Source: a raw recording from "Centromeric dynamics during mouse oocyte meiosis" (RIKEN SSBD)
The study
Confocal time-lapses of mouse oocytes, concerning SUMO, PIAS ligases, Sgo2 and PP2A at centromeres, and centromeric cohesion.

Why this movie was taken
It is one of several recordings of oocytes expressing dominant-negative PIAS tethered to kinetochores by a CENP-C fusion. Here the linker is, by its name, a cleavable Rec8 fragment (Rec8f); companion movies use a version named non-cleavable (nc), so the set allows comparison of the two. The recording was not selected for what it shows and may be uneventful. Left panel: green is mNeonGreen on the PIAS(dn)-Rec8f-CENP-C fusion, magenta is H2B-mCherry (chromosomes); maximum projection of 10 planes 2.6 µm apart, so depth is lost. Right panel: transmitted light, middle plane only. Field 30 µm, 0.119 µm per pixel. 145 frames, about 5.58 min apart, 0 to 803.1 min; five are missing and black. The meiotic stage at the start is not recorded. Whole-field jumps are probably microscope re-centring. Images are smoothed, gamma 0.8, with one fixed contrast per channel, so a weak channel can show mostly background; bleaching is uncorrected.
Question the movie was meant to answer (inferred from the construct names): where is the tethered fusion seen over time, and how do the chromosomes behave in an oocyte expressing it?

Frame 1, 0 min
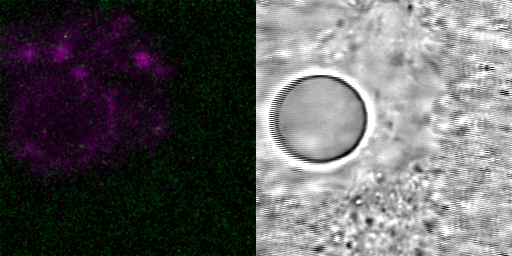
This mouse oocyte is still in prophase I arrest, with its nucleus, the germinal vesicle, intact. The smooth sphere about 10 µm across in transmitted light is its large, compact nucleolus, set in clearer nucleoplasm beside granular cytoplasm. H2B-mCherry marks decondensed chromatin: a faint haze, a partial rim around the nucleolus and several brighter clumps, probably chromocentres where pericentromeric heterochromatin gathers. No individual bivalents are resolved.

When arrest ends, Cdk1 activity normally dismantles the germinal vesicle, chromosomes condense into bivalents, and a spindle aligns them. At anaphase I, separase cleaves Rec8 cohesin along the arms, releasing homologues, while Sgo2-PP2A keeps centromeric Rec8 dephosphorylated and uncleaved, so sister chromatids stay paired until meiosis II.

The experiment asks whether PIAS-dependent SUMOylation at centromeres matters for this behaviour. CENP-C should carry dominant-negative PIAS to kinetochores, and the Rec8 linker, if separase can cut it, could release the PIAS part at anaphase. Whether mNeonGreen would leave with it depends on where the tag sits.

The fusion is barely above background now. A few specks, one over a chromatin clump near the nuclear edge, could be centromeres, but noise is as plausible; expression may be low or only beginning.

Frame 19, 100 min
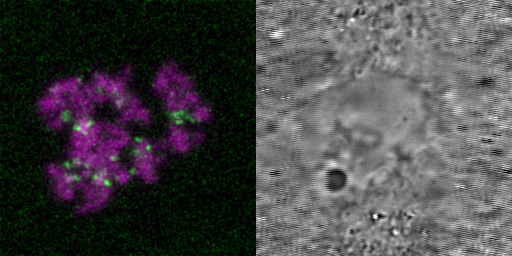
The oocyte has left prophase arrest and is breaking down its germinal vesicle, presumably through rising Cdk1 activity. Chromatin condensed first: by 84 min H2B-mCherry had brightened and resolved from haze and chromocentres into blocky masses, while the nuclear outline and an almost full-sized nucleolus persisted. Dismantling then came quickly. The nucleolus was shrinking by 89 min and had collapsed to about 3 µm by 95 min. By 100 min only a sphere about 2.5 µm across remains, probably its dissolving remnant, and the once smooth nuclear boundary is irregular and hard to trace around an organelle-poor zone. The chromosomes are compact but still clustered and unaligned.

The fusion appears on the chromosomes over the same interval, first as weak foci at 95 min and then, by 100 min, as some thirty discrete foci consistent with kinetochores. Such a sudden onset suggests that envelope breakdown let fusion made in the cytoplasm, too dilute to see, reach and concentrate on centromeres. Four other oocytes of this set also first show foci around breakdown, so the coincidence is unlikely to be chance, but cell-cycle-dependent CENP-C binding would look the same. Steadily accumulating expression fits less well. The scattered specks at 0 min did not persist as stable foci, so they were probably noise.

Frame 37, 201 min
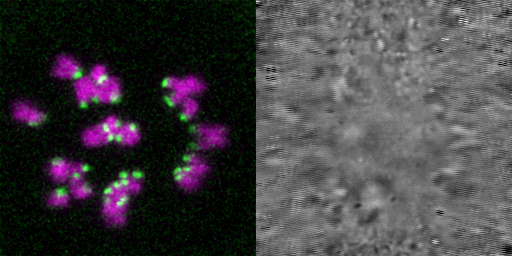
The oocyte has moved into prometaphase I. The clustered chromatin resolves quickly, separating into compact bodies by 134 min as H2B-mCherry signal sharpens, probably through condensin-driven compaction. About ten masses are visible, so several of the expected 20 bivalents must touch or overlap in projection.

The bodies then spread more slowly, and by 201 min most lie in a loose ring around a central group. Many fusion foci sit on the side facing the interior, with arms outward. This resembles the prometaphase belt known from mouse oocytes, where microtubules push arms outward while engaging kinetochores, but no spindle is labelled. There is no metaphase plate yet.

The fusion foci strengthen by 112 to 117 min and stay at chromosome ends or edges, often in pairs, supporting kinetochore identity in these telocentric chromosomes. Their retention is expected while separase is inactive.

The nucleolar remnant shrinks away by 151 min. The nuclear envelope is slower to clear: a wrinkled boundary, probably ruptured envelope, surrounds the chromosomes and lingers until about 167 min.

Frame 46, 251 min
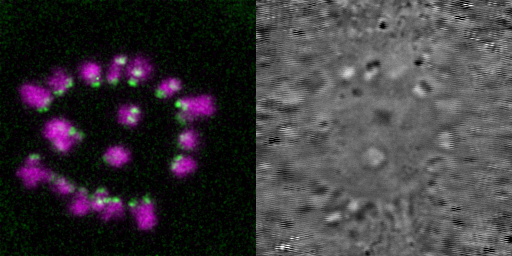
The oocyte is consolidating its prometaphase belt, as bivalents that were bunched together come apart and spread along the ring. The ring's overall extent hardly changes, so this is redistribution rather than expansion. The upper cluster loosens by 212 to 218 min and the lower one strings out by 245 min. The central group holds together until about 223 min, stretches, and then releases separate bodies. About 17 masses are now countable, which supports the earlier view that overlap hid much of the expected 20.

Most fusion foci face the interior and most arms point outward, as expected if a microtubule mass inside pulls on kinetochores while pushing on arms. The smoother, organelle-poor region now evident within the ring fits a growing spindle, though none is labelled. We may be looking roughly along its axis, so the few interior bodies could lie above or below the belt.

The fusion stays on the kinetochores, and no homologues are seen separating, consistent with inactive separase.

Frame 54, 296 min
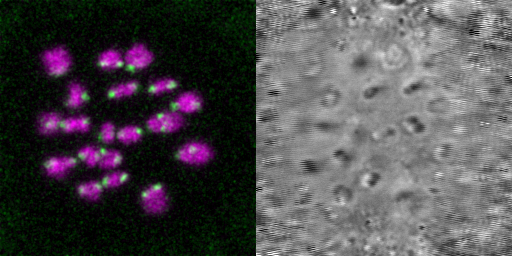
The oocyte is dissolving its prometaphase belt and beginning to stretch bivalents along a shared axis, probably because the spindle is becoming bipolar. The ring still holds at 257 min, but by 268 min its right and lower sides have opened and bivalents have moved into the interior. Reorientation follows: a few elongated bodies with fusion foci at opposite ends appear by 273 to 279 min, and by 290 to 296 min many lie in roughly parallel rows. Such opposed foci are probably homologous kinetochores pulled toward opposite poles while Rec8 cohesion on the arms holds the bivalent together.

Several peripheral bivalents still show their foci facing inward, so biorientation is incomplete and there is no plate. About 19 masses are countable, and none has visibly split.

The inferred axis lies near the image plane, so my view down the spindle axis was wrong or the spindle has since turned; rotation could contribute to the change. The fusion remains on kinetochores.

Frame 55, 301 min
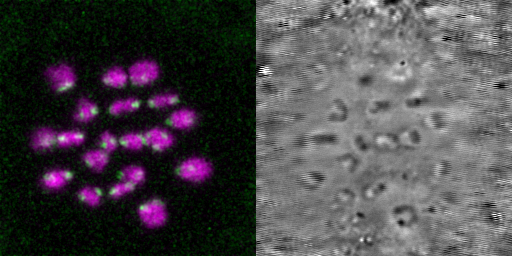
The oocyte is still sorting bivalents into biorientation on a spindle that is probably bipolar. Allowing for a small whole-field shift, most elongated bivalents hold their places and shared axis, with fusion foci near both ends, as expected if opposite pulls on homologous kinetochores are balanced.

Others are still moving. Two touching bodies in the lower centre come apart, one travelling roughly 2.5 µm within a single frame interval. Both had their own foci beforehand, so these are more likely neighbouring bivalents parting than homologues separating. The travelling one now has foci on opposite sides along the common axis, consistent with a kinetochore gaining or exchanging microtubule attachments, though tumbling could look similar.

Several peripheral bivalents remain round with foci facing inward, so congression is incomplete and there is no plate. About 19 masses remain countable. Fusion foci persist; their uneven brightness probably reflects the coarse depth sampling, not release from kinetochores.

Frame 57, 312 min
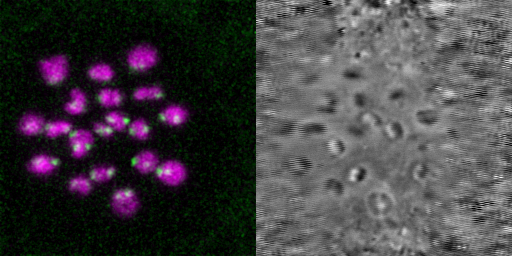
The oocyte has not settled into stable biorientation, and bivalents are still turning and trading places. One that lay lengthwise along the presumed spindle axis, foci at both ends, tilts by 307 min and looks shorter and rounder by 312 min, while its neighbour swings nearly perpendicular. My last note therefore overstated how balanced these attachments were. Unstable, repeatedly corrected attachments are expected in prometaphase I, probably through Aurora B/C, though tilting out of the image plane could also shorten a bivalent.

Congression continues unevenly. A peripheral bivalent moves inward with its fusion foci leading, consistent with kinetochore-directed pulling, while others stay at the edge and no plate forms.

At 307 min twenty bodies are countable, the full bivalent set, as a previously hidden one appears in the centre; by 312 min overlap lowers the count again. This supports intact bivalents, with homologues still joined. The fusion remains at kinetochores, with no sign of anaphase release.

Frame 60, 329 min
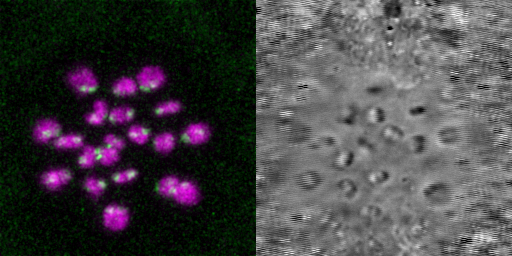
The oocyte remains in prometaphase I with two populations of bivalents. Several inner ones stay elongated along the presumed spindle axis throughout, with fusion foci toward opposite ends when both are resolved, suggesting that some have held stable biorientation. The large peripheral ones remain rounded, with paired foci facing inward, most clearly along the upper edge. Both homologues' kinetochores probably still sit on the same side of these bivalents. Earlier stretching in the inner spindle than at its rim is also known from normal mouse oocytes (PMC12457643), so the split need not be a defect.

The whole array rocks, turning clockwise by roughly 10° by 323 min and most of the way back by 329 min. Bivalents keep their relative places to within about half a micrometre, as if the spindle or the whole oocyte turned beneath them. Beyond this, the two outer upper bivalents draw inward by only about 1 µm and the lowest slides a little more than 2 µm sideways. No plate forms.

Near the centre, a large body resolves into two by 323 min, and a smaller neighbour joins them. These are most likely overlapping bivalents parting: both have foci, and about 20 bodies are countable at 329 min, the number expected before homologues separate. The fusion remains on chromosomes, with no sign of anaphase.

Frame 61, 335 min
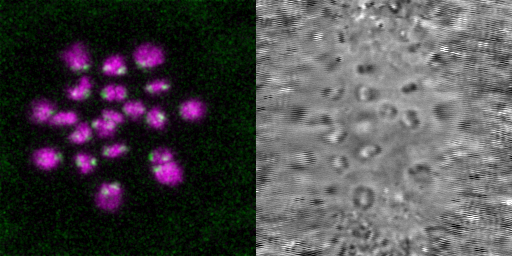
The oocyte remains in prometaphase I, with individual bivalents adjusting inside a largely stable arrangement. Most of the displacement is shared by the whole field; after allowing for it, most bivalents move by less than about 1 µm. In the central trio, the left body pulls away from the other two by just under 1 µm. A fusion focus stays at the facing edge of the remaining pair, supporting the reading of separate neighbouring bivalents.

At the lower right, the outer bivalent slides about 1.5 µm alongside its partner, and both show foci facing inward, consistent with kinetochore-led pulling. An elongated inner bivalent now shows a faint cleft between its two ends, each bearing a focus. This probably shows joined homologues under tension, not segregation, since the halves remain together and about 20 bodies are still countable.

Foci fade on the rightmost bivalent, but persist on most others, so focal position or orientation is a likelier explanation than separase cleavage. There is still no plate.

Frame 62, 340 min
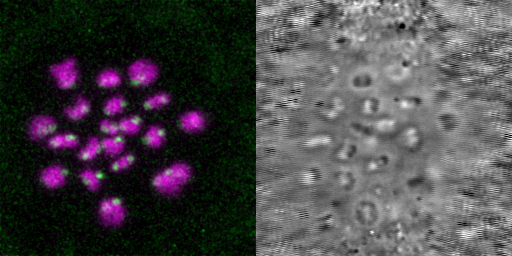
The whole bivalent array turns by roughly 5° about the spindle's line of view, while individual bivalents keep adjusting. After the shared displacement is removed, upper bivalents shift left and lower ones right, left ones move down and right ones up, and several elongated bivalents tilt the same way. Re-centring cannot rotate an array, so the spindle, or the whole oocyte, has probably turned.

In the centre, the last two members of the trio part by about 1 µm, and each becomes a neighbour of a different bivalent with its own fusion foci. This strengthens the view that they were separate bivalents. The bivalent with the faint cleft is still one body with foci at opposite ends, so its homologues have not separated.

The lower-right pair now overlaps; counting it as two, about 20 bivalents remain. Foci brighten on one left-hand bivalent as they dim on an upper one, favouring depth or orientation over cleavage. Peripheral bivalents remain, and there is no plate.

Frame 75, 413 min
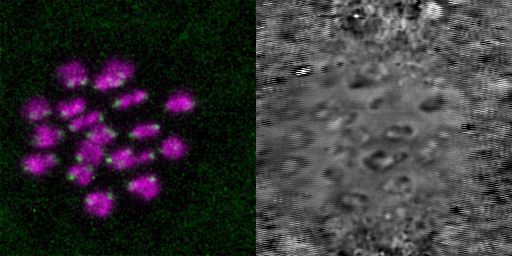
The oocyte stays in prometaphase I, but more of its bivalents come under tension along the shared, presumably spindle, axis. Several inner ones now form slim parallel rods with fusion foci at both ends, as expected when homologous kinetochores are pulled oppositely while arm cohesion holds.

Conversion may be reaching the edge: an upper-right bivalent, rounded with inward-facing foci at 351 to 363 min, shows foci at both ends by 402 to 413 min, probably having gained attachment to the opposite pole. Rounded bivalents persist along the left, upper and lower edges, so the array remains about 20 µm across without a plate.

At 351 min 20 separate bodies are visible; later overlap leaves about 18 masses. The lower-right pair parts and drifts to about 5 µm apart, confirming two bivalents. The common axis flattens around 390 min and tilts back, so the earlier turn was probably part of rocking rather than sustained rotation. Fusion retention and intact bivalents give no sign of separase activity.

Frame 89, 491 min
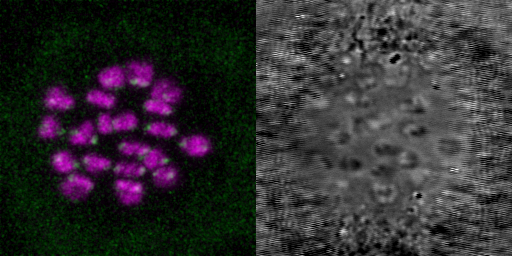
The spindle probably swings further within the oocyte while its bivalents remain in prometaphase I. The shared axis of the elongated bivalents turns roughly 30 to 40° between 413 and 491 min. Outer bivalents follow it, down on the right and up on the left, opposite to the turn at 340 min, with much of the turn coming in jumps of about 10°. This supports rocking, though whole-oocyte rotation could look alike.

Tension appears uneven. Slim rods with opposed foci reach about 4.5 µm at 441 min but are nearer 3.5 to 4 µm at 463 and 491 min, through weaker pulling or tilting out of plane. The bunched upper bivalents loosen after 441 min, yet peripheral rounded ones keep foci inward. The array still spans nearly 20 µm.

Twenty bodies at both 463 and 491 min argue against homologue separation. Some foci look dimmer, but depth or bleaching explains this better than separase cleavage. Congression is late: other work treats mouse oocytes as metaphase by about 5 h after envelope breakdown (PMC12457643), and three sister oocytes carrying the same fusion lined up in a band after 4 to 5 h, whereas this one has none after 6.5 h. The delay is therefore particular to this oocyte, and the fusion alone does not explain it.

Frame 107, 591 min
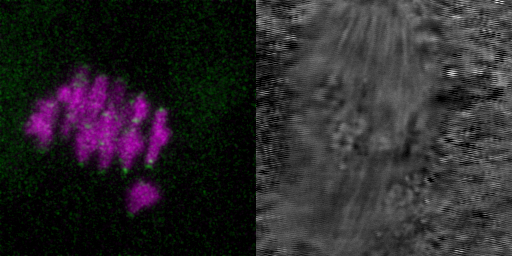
The oocyte finally assembles a metaphase-like plate nearly 8 h after envelope breakdown. Between about 502 and 541 min, inner bivalents swing by roughly 70 to 90° toward a new shared axis, while outer ones move mainly inward and hardly circle with them. This fits spindle-axis reorganisation better than rigid rotation, though turning in depth may contribute. The bipolar axis I inferred earlier was therefore probably provisional.

Congression is then fast: the nearly 20 µm array gathers into a band under 9 µm thick by 558 min, with fusion foci along both faces by 574 min. Transmitted light now shows spindle fibres on both sides, direct support for bipolarity.

The plate then loosens, thickening from about 8 µm at 569 min to 11 µm by 591 min as bivalents stretch into rods up to about 7 µm long, with foci near their ends. Homologues may be under strong tension or just beginning anaphase; no two sets have parted. One rounded body slips off the end of the plate after 569 min and stands clear of it by 591 min. Its foci lie toward the pole at 574 min, but one faces the plate at 586 min, so it could be a bivalent with both homologues attached to one pole or one pulled unevenly from both. Remaining foci show the fusion has not been lost entirely.

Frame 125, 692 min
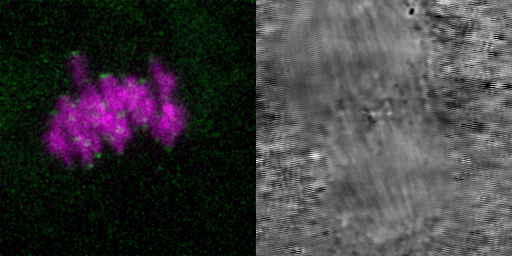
The oocyte holds at metaphase I, about 10 h after envelope breakdown, with its plate kept but never quite completed. The plate is loosest at about 597 min, nearly 13 µm deep with off-plate bodies included, and draws back to 9 to 10 µm by 608 min. No two sets of chromosomes have parted, so the stretched rods at 591 min were probably homologues under tension rather than early anaphase.

The off-plate body nears the plate abruptly by 608 min, remains at its edge through 641 min, and seems to merge with its end by 675 min, with fusion foci toward and away from the plate at 658 min. It has probably gained attachment to the opposite pole. Meanwhile another body protrudes toward the upper pole and is almost detached at 658 min, returning only partly. Such unstable alignment could keep the checkpoint restraining APC/C and hence separase, though neither is measured.

Spindle fibres, rods and plate turn together counter-clockwise by roughly 35 to 45°, showing that the spindle turns with its chromosomes. Fusion foci lined both faces of the central cluster at 608 min and keep nearly the same brightness to 692 min, so there is no sign of further loss.

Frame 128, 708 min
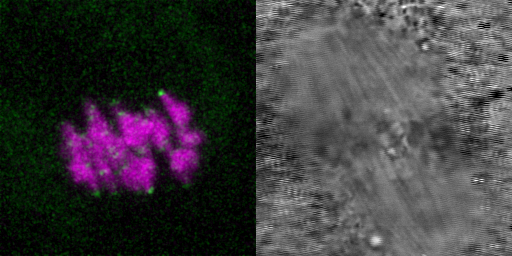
The oocyte remains at metaphase I, completing alignment while its spindle turns. The bivalent protruding toward the upper pole at the left of the plate is largely drawn back by 697 min, its tip about 2 µm nearer its neighbours, as expected if pull from the opposite kinetochore wins. The right-hand body still protrudes.

Spindle fibres and several rods lean roughly 15° further, but the plate's outline does not turn with them and becomes oblique to the spindle. Bivalents have probably pivoted or slid along neighbouring fibres rather than moving as one rigid block.

By 708 min, clefts divide upper from lower chromatin on the right and near the centre. These could mark homologues straining or starting to part, but neighbouring masses still touch and no two sets exist, so shifting overlap is as likely. Fusion foci persist at outward tips, one notably bright at the right-hand body's poleward end; this gives no support to general release by separase.

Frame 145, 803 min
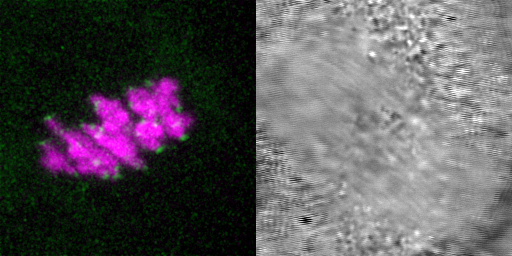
The oocyte remains in metaphase I to the end of the recording, almost 12 h after envelope breakdown, with its homologues still together. The clefts at 708 min did not herald anaphase. The right-hand body stands apart at 725 min but rejoins its neighbours by 742 min, and the array becomes a compact plate about 8 µm thick by 758 to 770 min.

Spindle fibres turn by a further 30° or so, and the rods swing with them. The plate follows only about half as far, so it stays skewed, roughly 60° to the fibres rather than square across them. Bivalents have probably pivoted with their fibres and slid past one another. Alignment loosens once more by 803 min, as upper bodies protrude and gaps reopen.

Fusion foci still line both faces, as expected for kinetochores of joined homologues. They brighten again after 740 min together with H2B-mCherry, probably because the chromosomes pack tighter or move to a better-imaged depth, so part of their earlier dimming was not loss of fusion. The linker's cleavage at anaphase is untested here. Two of three sister oocytes carrying the same fusion did part their homologues, about 6 and 9.5 h after breakdown, so the fusion does not block anaphase outright. Persistent checkpoint signalling is plausible, and imaging stress or an interaction with the fusion remains possible.

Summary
Meiosis I should separate homologues but keep sister chromatids paired, so kinetochores must biorient each bivalent before separase cuts arm cohesin. This oocyte begins in prophase arrest with decondensed chromatin around a large nucleolus. Chromatin condenses by 84 min, the nucleolus collapses and the germinal vesicle breaks down by about 95 to 100 min, when fusion foci appear on the chromosomes. Bivalents individualise and form a prometaphase belt by 201 min, mostly with kinetochores inward and arms outward. From 268 to 296 min the belt opens and many inner bivalents stretch along a shared axis, but peripheral ones remain rounded, inner ones keep re-adjusting, and the whole array rocks by about 10°. Between about 502 and 541 min the inner axis swings by 70 to 90°, and by 558 min the array has gathered into a plate, with spindle fibres clear in transmitted light by 591 min. The plate loosens, tightens and turns with its spindle, is most compact at 747 to 770 min, and loosens again by 803 min. Homologues never visibly segregate, so the oocyte ends in metaphase I, nearly 12 h after envelope breakdown.

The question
The movie answers it partly. The fusion is not distinguishable from background at 0 min, appears as weak chromosomal foci at 95 min and many by 100 min, and stays at probable kinetochores through 803 min. Paired inward foci at 296 and 335 min, opposed foci on elongated bivalents, and foci along both plate faces at 574 and 803 min support this location. Foci dim to about 500 min but partly recover after 740 min together with H2B-mCherry, so depth or packing explains some of the change, with bleaching likely too. Chromosomes condense, biorient unevenly, form a plate late, and do not separate; counts of 20 at 307, 463 and 491 min support intact bivalents. Without anaphase, linker cleavage and sister cohesion go untested. Three sister oocytes with the same fusion lined up in a band 4 to 5 h after breakdown, and two of them divided, at about 6 and 9.5 h. One non-cleavable oocyte divided at about 8 h. The slow plate here is therefore an individual delay, and the fusion does not forbid anaphase. Oocytes without it are still needed.

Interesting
1. Kinetochore foci appear together with envelope breakdown, here and in four companion oocytes. Envelope loss may admit cytoplasmic fusion, or CENP-C binding may be cell-cycle regulated. The timing is clear; the cause is uncertain. Hold oocytes in arrest with milrinone while expression accumulates, and compare fusions with and without a nuclear localisation signal.

2. Inner bivalents stretch by 296 min, while many peripheral ones stay rounded until the plate forms after the axis swing. Inner bivalents also stretch first in normal mouse oocytes, and reduced Kif11 leaves the outer ones unstretched and delays or blocks anaphase (PMC12457643). Here the gap between the two populations lasts unusually long, perhaps because spindle elongation was late. I am moderately confident in the populations, less so in the cause, since depth is lost and microtubules are unlabelled. Image microtubules and spindle poles in finer three-dimensional stacks, and test attachment by cold-stable fibre assays.

3. The plate repeatedly loosens during a prolonged metaphase I: it thickens from about 8 to 11 µm between 569 and 591 min, with bodies protruding again at 658 and 803 min. Chromosome bands in two sister oocytes loosen as well, and one of these later divided, so loosening alone does not predict arrest. Unstable attachments may sustain the checkpoint, which is a guess. Measure Mad2 and securin, add an Mps1 inhibitor, and compare uninjected oocytes and a PIAS-free CENP-C fusion.

